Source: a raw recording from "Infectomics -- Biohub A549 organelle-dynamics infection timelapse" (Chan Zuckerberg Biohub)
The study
Live A549 human lung adenocarcinoma cells carrying a fluorescent organelle reporter are imaged over time on Mantis, a combined label-free and light-sheet microscope, either uninfected or infected with Zika or dengue virus (MOI 5). The collection was made to follow organelles during infection.

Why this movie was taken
It is one of 12 uninfected control fields with this marker (well B4; no virus or vehicle added). Nobody chose it for what it shows, and it may be uneventful. Top: fluorescence, green = G3BP1 (cytosolic; gathers in stress granules), magenta = mCherry viral infection sensor. From general knowledge, not the record, such sensors are anchored in the endoplasmic reticulum and move into the nucleus once cut by the viral protease. Bottom: label-free phase of the same field, one plane. 44 frames, 27.6 min apart, from 4 h to 23.8 h after the plate's other wells were infected; 0.183 µm per pixel. Fluorescence is a projection that may not span the whole cell depth, at gamma 0.7; the brightest parts can saturate. Bleaching, drift and focus are uncorrected. Fields of one well can overlap.

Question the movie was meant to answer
Without virus, how do G3BP1, the sensor and the cells' appearance behave over about 20 h, as a baseline for the infected wells?

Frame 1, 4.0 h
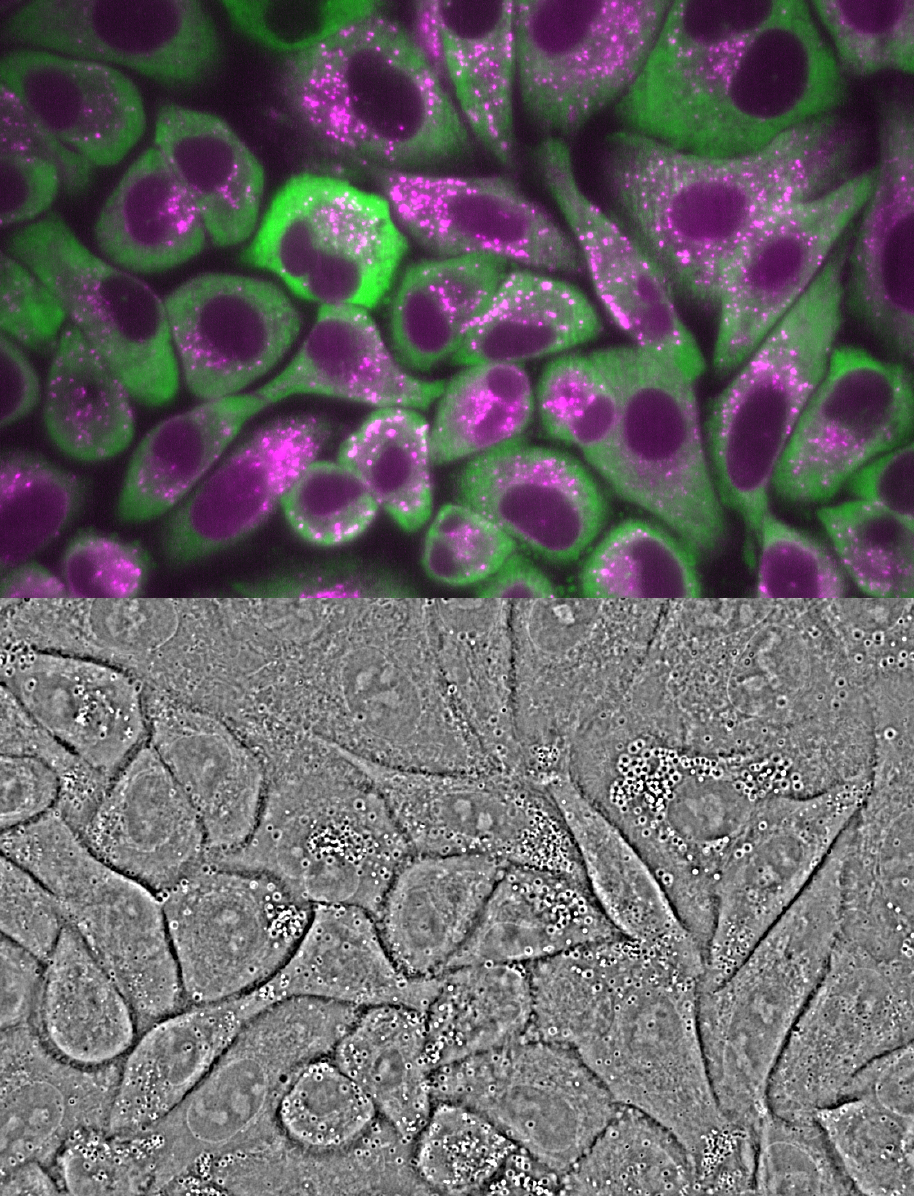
These A549 cells, an epithelial line from a lung adenocarcinoma, form a nearly confluent, mostly spread sheet in which two reporters keep watch for stress and infection. G3BP1 is an RNA-binding protein that is normally dispersed in the cytosol. When translation stalls and untranslated mRNA accumulates, it condenses with that RNA into stress granules. The mCherry sensor should stay tethered to the ER until a flavivirus protease cuts it and it enters the nucleus. With no virus here, the field asks how much both reporters vary on their own.

At this point the cells look unstressed: G3BP1 fills the cytoplasm smoothly, is excluded from nuclei and forms no obvious granules. One cell with an indented nucleus holds far more G3BP1 than its neighbours, probably from uneven expression or a thicker cell body, yet its G3BP1 is not condensed either.

The sensor is brightest in cytoplasmic puncta, often clustered beside the nucleus, but these hold only about a fifth of its cytoplasmic signal. The rest is a diffuse haze, as expected from an ER network too fine to resolve here. The puncta are probably lysosomes or autophagic bodies, where mCherry resists acid and degradation. Nuclei also carry sensor signal, typically about 0.6 of that in the surrounding cytoplasm, so faint nuclear mCherry alone cannot indicate infection. Phase shows intact nuclei with nucleoli, and some cells packed with refractile granules, possibly lipid droplets or lamellar-body-like vesicles.

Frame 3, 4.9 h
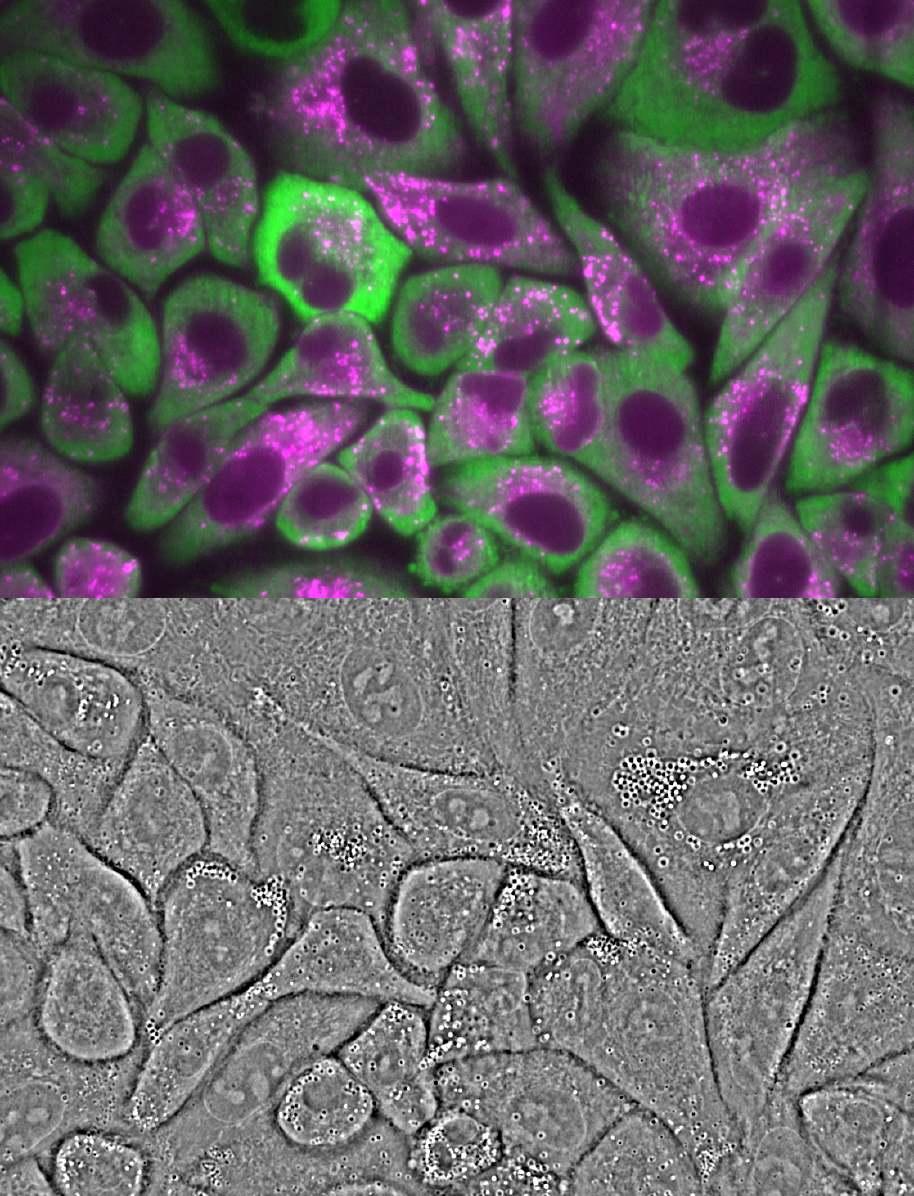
The monolayer keeps remodelling without a visible stress response. Cells shift against their neighbours and change outline, as motile A549 cells do, while G3BP1 stays diffuse in the cytoplasm, even in the cell that expresses most of it. In other cells G3BP1 overexpression alone can drive stress granule assembly (PMC13036192). It has not done so here, probably because little untranslated mRNA is available to bind it or because the level is still too low.

One small, granule-rich cell contracts and rounds by 4.5 h and stays that way, with small G3BP1-containing protrusions at its margin. It holds two nuclei or a deeply lobed one, and these areas still exclude G3BP1, so it has not entered open mitosis; weak attachment, retraction or early injury are all possible.

The sensor puncta rearrange within cells, consistent with vesicle transport, and show no general shift into nuclei. In one cell, the refractile granules spread from a compact cluster along the cell's edge while the sensor puncta stay mostly on the other side of the nucleus. At least there, the granules and the sensor-bearing bodies are probably different compartments.

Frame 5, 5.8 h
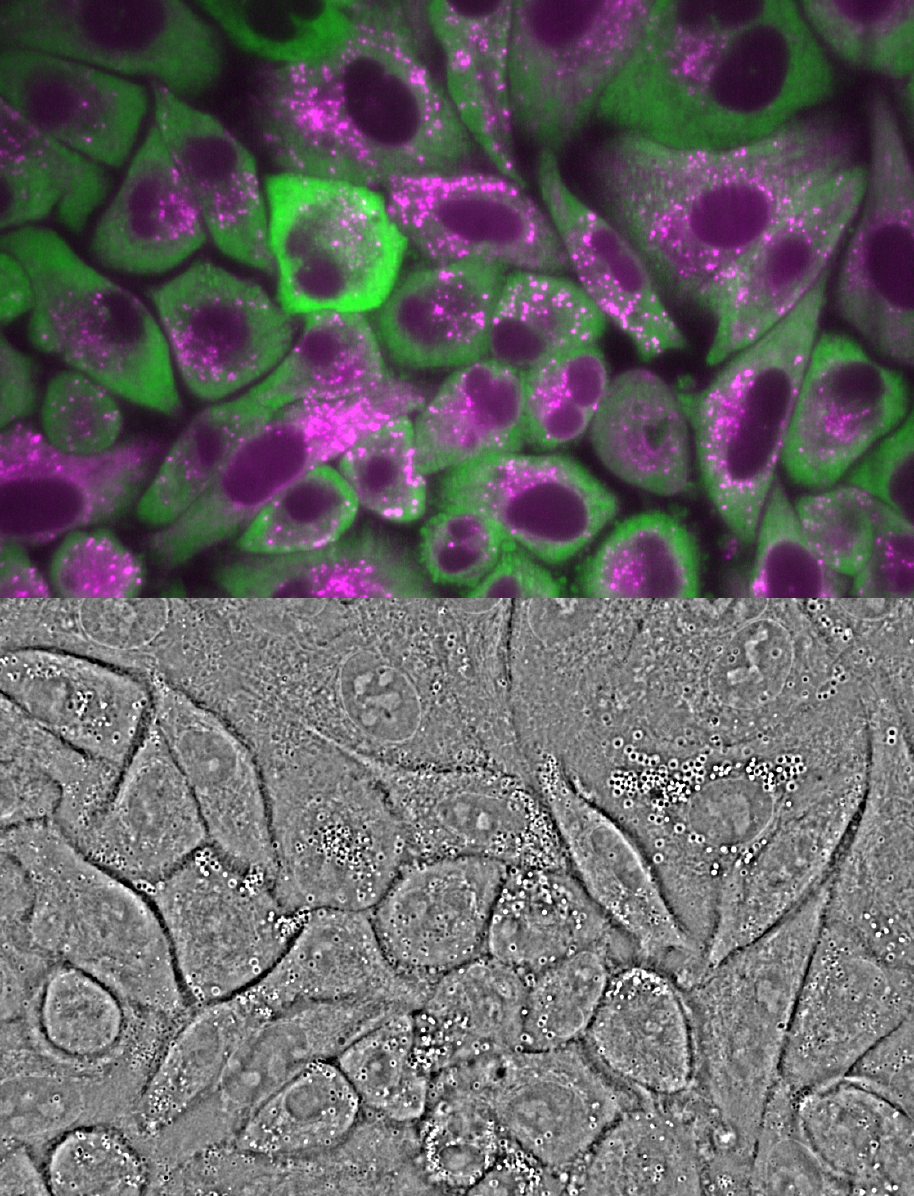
One spread cell has probably entered mitosis. At 5.4 h it is still flat, with a large oval nucleus that excludes G3BP1. By 5.8 h it has rounded and pulled back from its neighbours, and the clear nuclear boundary is gone. G3BP1 and the sensor now mix through most of the cell around a small irregular central area, which may be condensed chromosomes. Nuclear-envelope breakdown would explain this by letting cytosolic protein into the former nuclear space, while cortical actomyosin contraction would drive the rounding. A later division would confirm it; detachment or injury remains possible. For the baseline, sensor redistribution here probably reflects mitosis rather than viral cleavage.

The G3BP1 in this cell shows no obvious granules. The small cell that rounded earlier still excludes G3BP1 from its nucleus and again carries blebs. In a spindle-shaped cell, sensor-bearing bodies gather at one end, consistent with vesicle transport along microtubules or with the cell body shifting.

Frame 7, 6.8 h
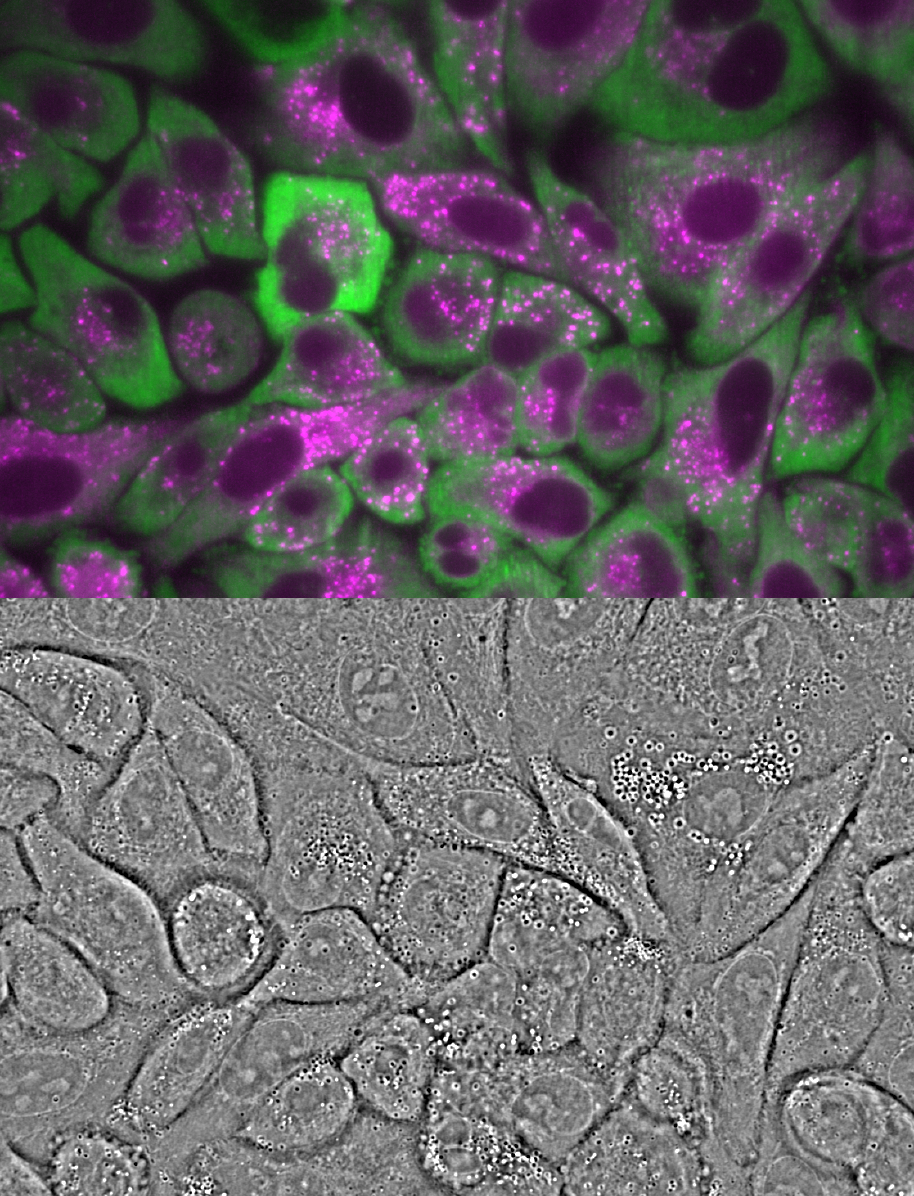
Two cells pass through mitosis in this interval and a third enters it. The first, round at 5.8 h, has most likely finished. At 6.3 h it is smaller and irregular, with G3BP1-containing protrusions around it, as expected if the cortex blebs during cytokinesis. By 6.8 h a cell beside its neighbours again excludes G3BP1 from a nuclear area, consistent with the envelope re-forming and import clearing cytosolic protein. A small granular body next to it in phase, faint in fluorescence, is probably the second daughter lying higher.

A large cell at the right edge goes faster still. It is spread around an intact nucleus at 5.8 h; at 6.3 h it is round, with both reporters mixed around an irregular dark centre, probably condensed chromosomes. By 6.8 h two bodies lie in its place, the upper one with a nuclear area back, so this is a division completed within about an hour.

The third, still spread at 6.3 h with a nucleus that excludes G3BP1, is round by 6.8 h, with both reporters mixed through it. G3BP1 forms no obvious granules in any of them, so these shape changes bring no visible stress response.

The small blebbing cell stays rounded with its paired nuclear areas intact, which argues further against mitosis. Elsewhere the sensor shows no shift into nuclei.

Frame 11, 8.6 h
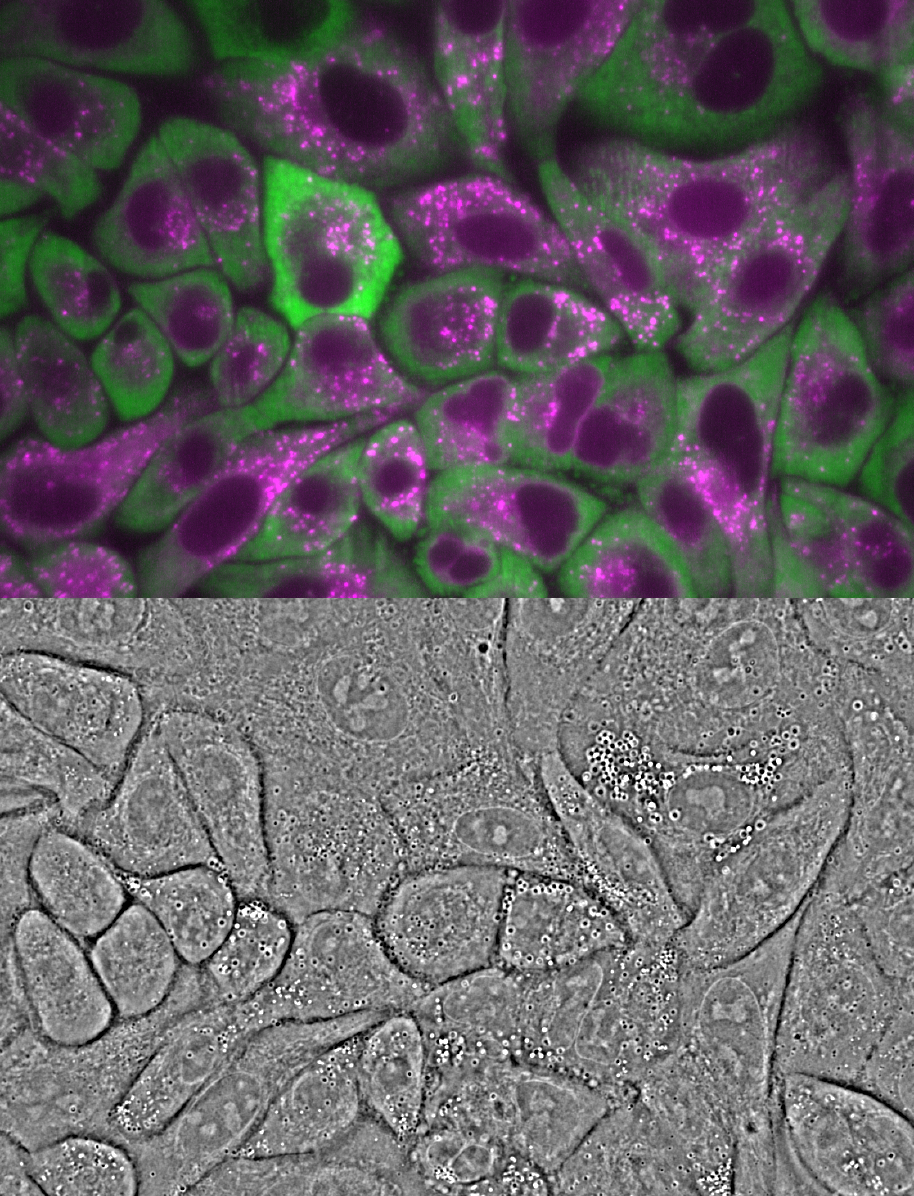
The cell that rounded at 6.8 h divides, confirming that it was in mitosis, and a neighbour follows. By 7.2 h two bodies replace the first cell. They look unequal, perhaps because one lies higher or has taken more cytoplasm, and the smaller keeps many of the refractile granules. Both exclude G3BP1 from nuclear areas by 7.7 h and then flatten, as expected once the envelope re-forms and the daughters regain adhesion.

The neighbour still has a nucleus at 7.2 h. It is round, with no clear nuclear boundary, at 7.7 h and is two cells by 8.1 h, with small nuclear areas that have enlarged by 8.6 h. This probably reflects decondensing chromatin and resumed import. The two earlier divisions are also settled: by 7.2 h the small granular body beside the first pair shows a nucleus of its own, so it is the second daughter, and both cells at the right edge are nucleated and spreading. Mitosis here passes within two or three frames, so furrows are easily missed.

G3BP1 forms no persistent granules through these divisions. The daughters' nuclei carry only weak sensor signal, like their neighbours, so mitotic mixing was transient and is a baseline event that could be mistaken for infection.

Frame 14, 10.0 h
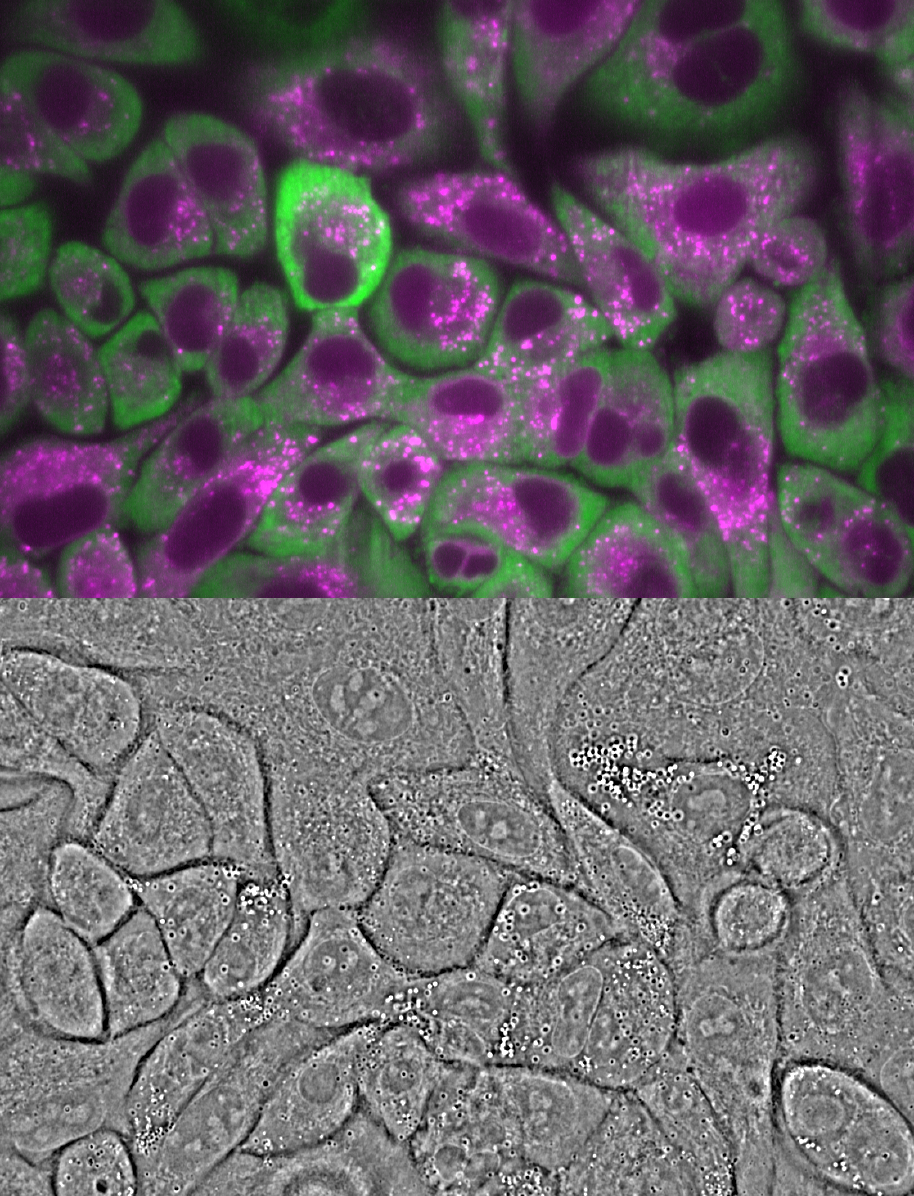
Another cell divides, adding to the sheet's baseline turnover. At 9.1 h it is still spread and elongated, with a nucleus that excludes G3BP1. By 9.5 h it has rounded and pulled back, its nuclear boundary lost, and by 10.0 h two round bodies of similar size sit side by side. Both contain many sensor puncta, so the sensor-bearing bodies were probably shared out as existing vesicles. A nuclear area is only hinted at in one daughter, consistent with envelopes still re-forming. The cell's retraction leaves a gap that neighbours have not yet filled.

The cell richest in G3BP1 draws in its corners and becomes oval while keeping its nucleus, probably through altered adhesion or contractility rather than mitosis. Its pale puncta lie where sensor bodies overlap bright diffuse G3BP1, so they are not good evidence of stress granules.

Elsewhere, a granule-rich cell flattens as its sensor bodies disperse. One neighbour's notched nucleus smooths to an oval, perhaps as cytoskeletal forces change or the nucleus turns.

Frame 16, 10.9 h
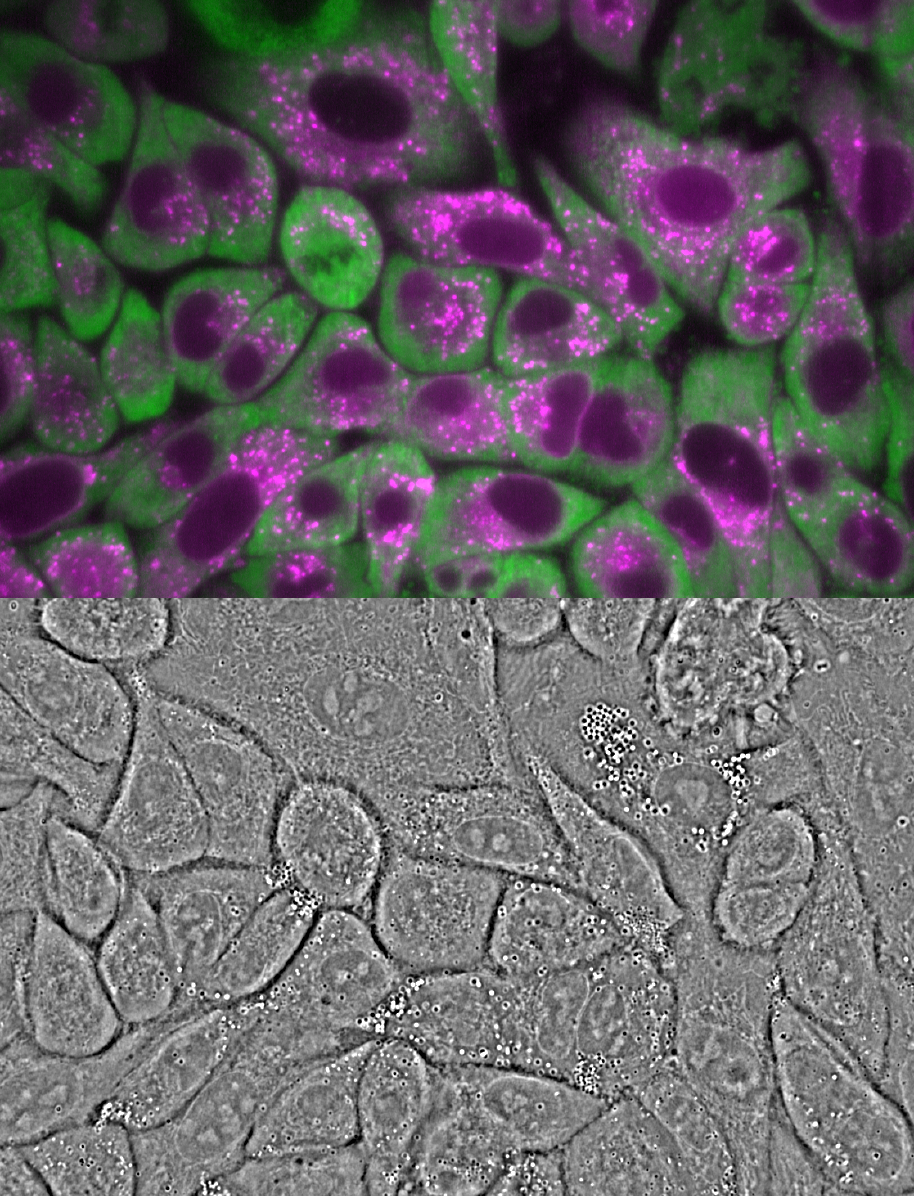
Mitosis sweeps through several cells at once. The cell richest in G3BP1 had spread again into corners at 10.4 h with its nucleus intact, so its oval shape at 10.0 h was a passing change in adhesion or contractility. By 10.9 h it is round, and both reporters fill the former nuclear space except for an irregular central band, probably chromosomes aligned at metaphase. The sensor bodies lie mostly to one side of the band. Its G3BP1 signal falls sharply, probably through mixing into the nuclear volume and rounding partly out of the imaged depth, without granules forming.

At the top edge, two neighbouring cells retract together by 10.4 h, leaving retraction fibres on the surface they vacate. One is a pair of nucleated daughters by 10.9 h. The other, which had a lobed or double nucleus, has lost its nuclear outline by 10.4 h and is then rough, blebbed and patchy. Nuclear loss with rounding on fibres points to mitosis, perhaps a disturbed cytokinesis, although death is possible; either would be a virus-free event resembling viral damage.

The daughters of the last division press together and now exclude G3BP1 from nuclear areas, supporting re-formed envelopes. Elsewhere, neither stress granules nor a general shift of sensor into nuclei appears.

